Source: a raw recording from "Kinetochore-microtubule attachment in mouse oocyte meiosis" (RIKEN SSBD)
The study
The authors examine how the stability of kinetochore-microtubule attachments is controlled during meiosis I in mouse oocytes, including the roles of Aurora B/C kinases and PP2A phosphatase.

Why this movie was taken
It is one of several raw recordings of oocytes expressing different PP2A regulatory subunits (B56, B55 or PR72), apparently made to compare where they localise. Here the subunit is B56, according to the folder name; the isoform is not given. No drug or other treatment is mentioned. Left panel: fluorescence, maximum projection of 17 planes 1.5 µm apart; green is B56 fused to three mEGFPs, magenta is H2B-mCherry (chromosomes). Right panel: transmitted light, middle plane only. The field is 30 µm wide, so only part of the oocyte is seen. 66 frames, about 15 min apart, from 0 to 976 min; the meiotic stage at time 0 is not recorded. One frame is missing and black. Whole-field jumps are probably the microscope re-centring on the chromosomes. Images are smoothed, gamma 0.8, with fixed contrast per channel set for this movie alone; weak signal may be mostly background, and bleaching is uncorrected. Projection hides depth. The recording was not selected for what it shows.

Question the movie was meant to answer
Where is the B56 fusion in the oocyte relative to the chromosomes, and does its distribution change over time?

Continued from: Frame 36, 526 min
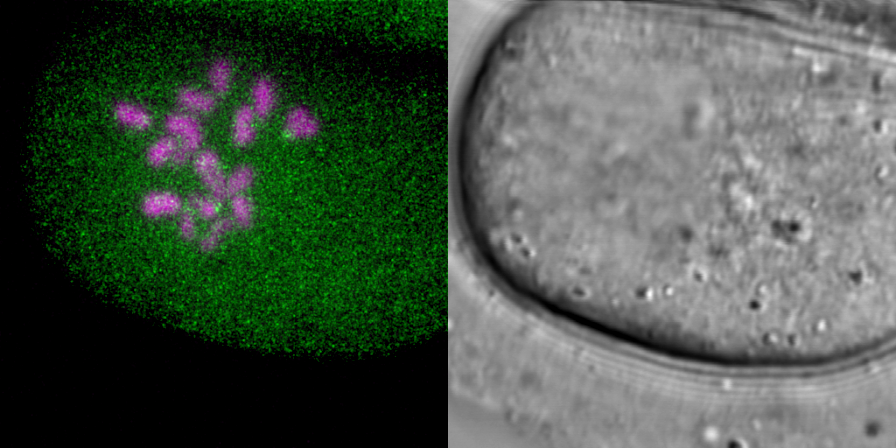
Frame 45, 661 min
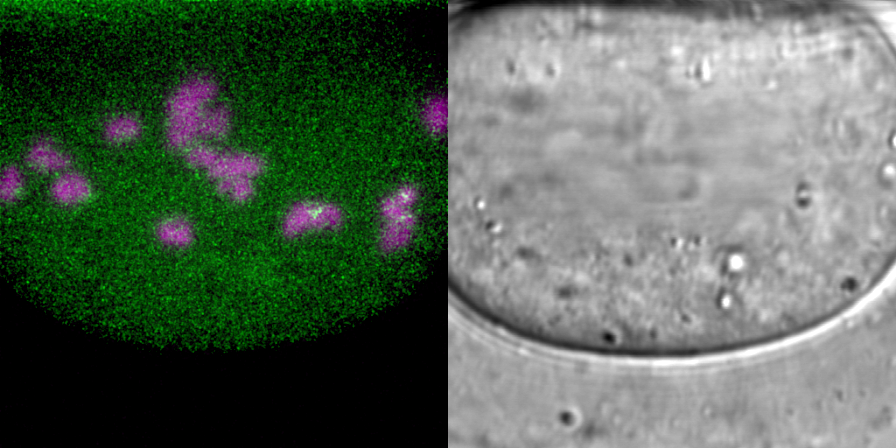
The first polar body keeps scattering its chromosomes, though not steadily. Their patch widens from 14 to about 28 µm by 571 min, regathers to about 16 µm at 601 to 616 min, then spreads across the 30 µm field by 661 min, cropped at both ends, with some bodies clumped. My 526 min picture of simple dispersal was incomplete. Disordered microtubules may pull them in changing directions, but a rolling cell would also alter the projected spread. Chromatin stays condensed, and no nucleus re-forms. At 616 min the cell measures roughly 30 by 23 µm, supporting its identity.

A bright B56 body up to 4 µm long at the boundary with the adjoining cell, seen from 541 to 601 min, may be a midbody remnant. It shifts along the polar body's flank, which suggests sliding or rolling.

B56 foci return to the polar body's chromosomes. About nine stand out at 541 min and seven at 646, with none around them in the cytoplasm, and fewer appear at most times between. Many sit at one end or edge of a separate chromosome, as a telocentric mouse centromere would. Centromeric or kinetochore rebinding is therefore much likelier than at 526 min, though most B56 stays diffuse and which chromosomes show a focus varies.

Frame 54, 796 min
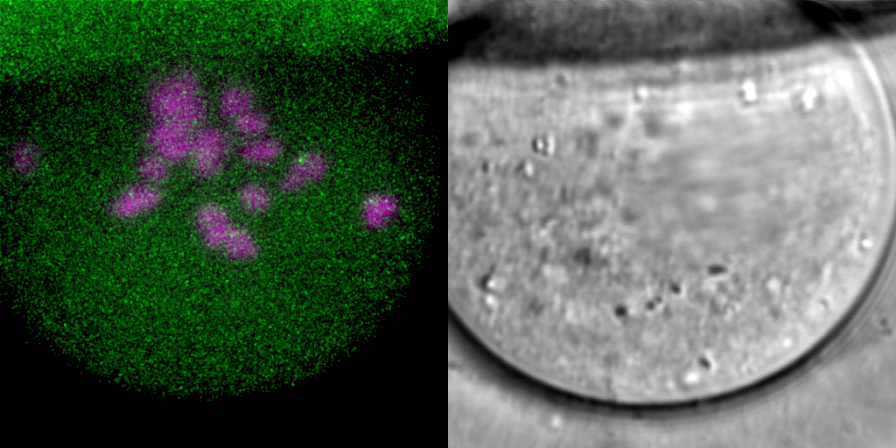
The first polar body keeps redistributing its condensed chromosomes without reaching a stable spindle arrangement. They split into two clusters by 706 min, string into irregular chains by 721, and regather from 751 to 796 min into a patch about 14 by 13 µm, with one outlier on each side. Unbalanced microtubule forces could do this, though rolling would also alter the projection. Faint streaks cross the granule-poor zone, but no consistent pole or plate emerges. No nucleus re-forms and the cell does not fragment.

B56 remains mostly soluble, but one to three small foci stand out on chromosomes in every frame from 706 to 796 min, on changing bodies; the brightest marks an outlier at 781 and fades by 796. This favours weak centromeric or kinetochore binding, variably detected, over lasting enrichment on particular chromosomes. A bright, cropped B56 spot at the polar body's flank at 706 min may be the boundary body seen until 601, so a midbody remnant could have lasted longer than its last clear view.

Chromosomes now lie inside the B56-poor strip beside the boundary, so that strip is probably polar-body cytoplasm shaded by the adjoining cell, not the intercellular gap I inferred at 511 min.

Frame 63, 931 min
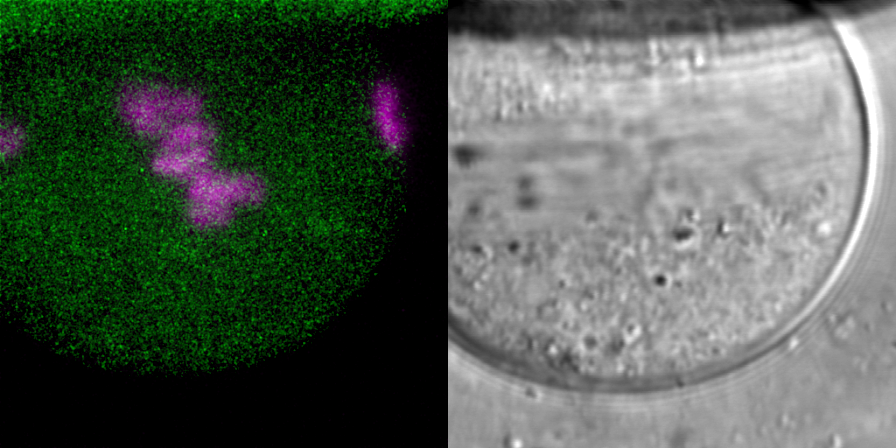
The first polar body now seems to have organised a bipolar, metaphase-like spindle, which updates my 796 min view that no consistent plate or pole emerges. After remaining broad at 811 and 841 min, its main chromosome group narrows by 871 min into an oblique band that persists to 931, when it is about 12 by 5.5 µm. Transmitted-light streaks sharpen across the granule-poor zone and run past the band, probably as spindle fibres, though they cross it obliquely.

Alignment remains incomplete. A few chromosomes stay outside the band on either side, already separate from the main group at 841 min and roughly 12 to 13 µm from the band's centre at 931. The two on the cortex side, distinct from 826 min, almost touch the cortex at the end. The outliers may be held near opposite poles by faulty attachments. The inner of two bodies on the other side is no longer separate by 931, perhaps having joined the band. No segregation follows.

B56 remains mostly soluble, but foci recur on the cortex-side outliers in every frame from 826 to 916 min, then become indistinct; one also marks an opposite-side outlier at 856 and 871. Such clear foci are rare in the band. This strengthens the case for centromeric or kinetochore binding, perhaps favoured where tension is low.

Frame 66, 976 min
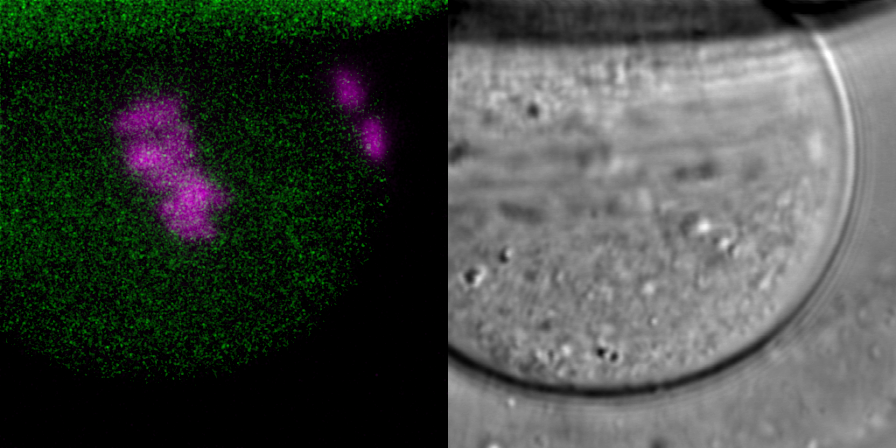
The first polar body keeps its spindle-like arrangement and draws its main chromosomes into a neater plate, supporting my 931 min reading. Projecting bodies at both ends of the band are taken in by 961 min. The band shortens to about 11 by 5 µm and turns more nearly perpendicular to the streaks, as bipolar pulling would produce, though rolling could contribute.

The cortex-side body narrows at its middle by 961 min and shows as two at 976, their centres about 4 µm apart. Two chromosomes already lay there separately between 826 and 871 min, and they now part along the cortex, not toward opposite poles. Two neighbours coming apart again is therefore likelier than anaphase. The opposite outlier probably left the field as the cell shifted.

Soluble B56 drops by about two fifths in the polar body between 961 and 976 min, against about a fifth in the adjoining cell. Uniform bleaching cannot explain the difference; altered sampling depth or local loss could, and a change in a single frame favours sampling. Faint specks on the outliers barely exceed noise, so the polar body's B56 foci, clear on some chromosomes earlier, are now undetectable. The strongest sustained enrichment in this movie remains that at bivalent ends before anaphase I.

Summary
This oocyte converts prophase chromatin into bivalents, orients them under opposing pulls, then separates homologues. At 0 min the germinal vesicle encloses chromatin and excludes B56. Its envelope opens between 15 and 30 min, admitting B56 as the chromatin condenses. Bivalents resolve by 60 min, scatter by 90, and co-orient from about 135 to 255, implying that a bipolar spindle forms, though tubulin is unlabelled. B56 foci first appear on them at about 240 min and multiply as they converge into a staggered band by 285, many at bivalent ends, where PP2A could oppose Aurora B/C and stabilise attachments. From 315 to 405 min the array turns and the cortex comes steadily nearer, through spindle movement or oocyte rolling. Homologues separate between 405 and 420 min, and most B56 foci disappear. By 511 min two cell bodies adjoin. The smaller, probably the first polar body, disperses its condensed chromosomes, then gathers most into a plate-like band from 871 to 976 min. The oocyte's retained chromosomes were not followed.

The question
Partly answered. B56 is mainly cytoplasmic and nucleus-excluded at 0 min, then diffuse among the chromosomes from 30 min, with no convincing foci through 225. Several stand out at 240 to 255 min, about thirteen at 285, and they are clearest from 330 to 405, at many bivalent ends and sometimes at both. That placement fits kinetochores or adjacent centromeres, but no marker separates the two. Most foci are gone at 420 min, so the distribution changes with meiotic progress. Foci return to some polar-body chromosomes, clearest at 541 and 646 min, and are undetectable from 931. Two of three other B56 oocytes in this series show the same gain and loss around meiosis I, and two B55 oocytes show none, which argues against bleed-through from the chromosome label. A large soluble pool, noise, fluctuating brightness and the unknown isoform prevent measuring recruitment, and so few cells cannot establish typical timing.

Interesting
The oocyte enters anaphase from a staggered band at 405 min, without a tight plate. The checkpoint may tolerate imperfect alignment, as earlier work on oocytes suggests (PMC3898714), or tilt may hide a better plate. I am moderately sure of the stagger. Three-dimensional kinetochore tracking with Mad2 imaging would test this.

The probable polar body scatters condensed chromosomes, then forms a plate-like band by 871 min, leaving outliers near its cortex, and B56 foci favour those outliers over the band. It may retain M-phase activity and spindle-building capacity, with B56 recruited where tension is low. I am fairly sure of the gathering, less so of the spindle, because rolling alters the projection. Imaging tubulin, kinetochores and a Cdk1 activity sensor in whole cells would help.

A bright B56 arc appears at 435 min, and a compact body lies at the intercellular boundary from 541 to 601, perhaps again at 706. Another B56 oocyte also shows a bright compact body that comes to lie at its division boundary, so this is not unique to one cell. B56 may associate with the central spindle and midbody, as a B56-family subunit does in HeLa cells (PMC5586252), but linking the sightings is still a guess. Labelling tubulin and a midbody protein, with mEGFP-only and endogenous B56 controls, would test it.

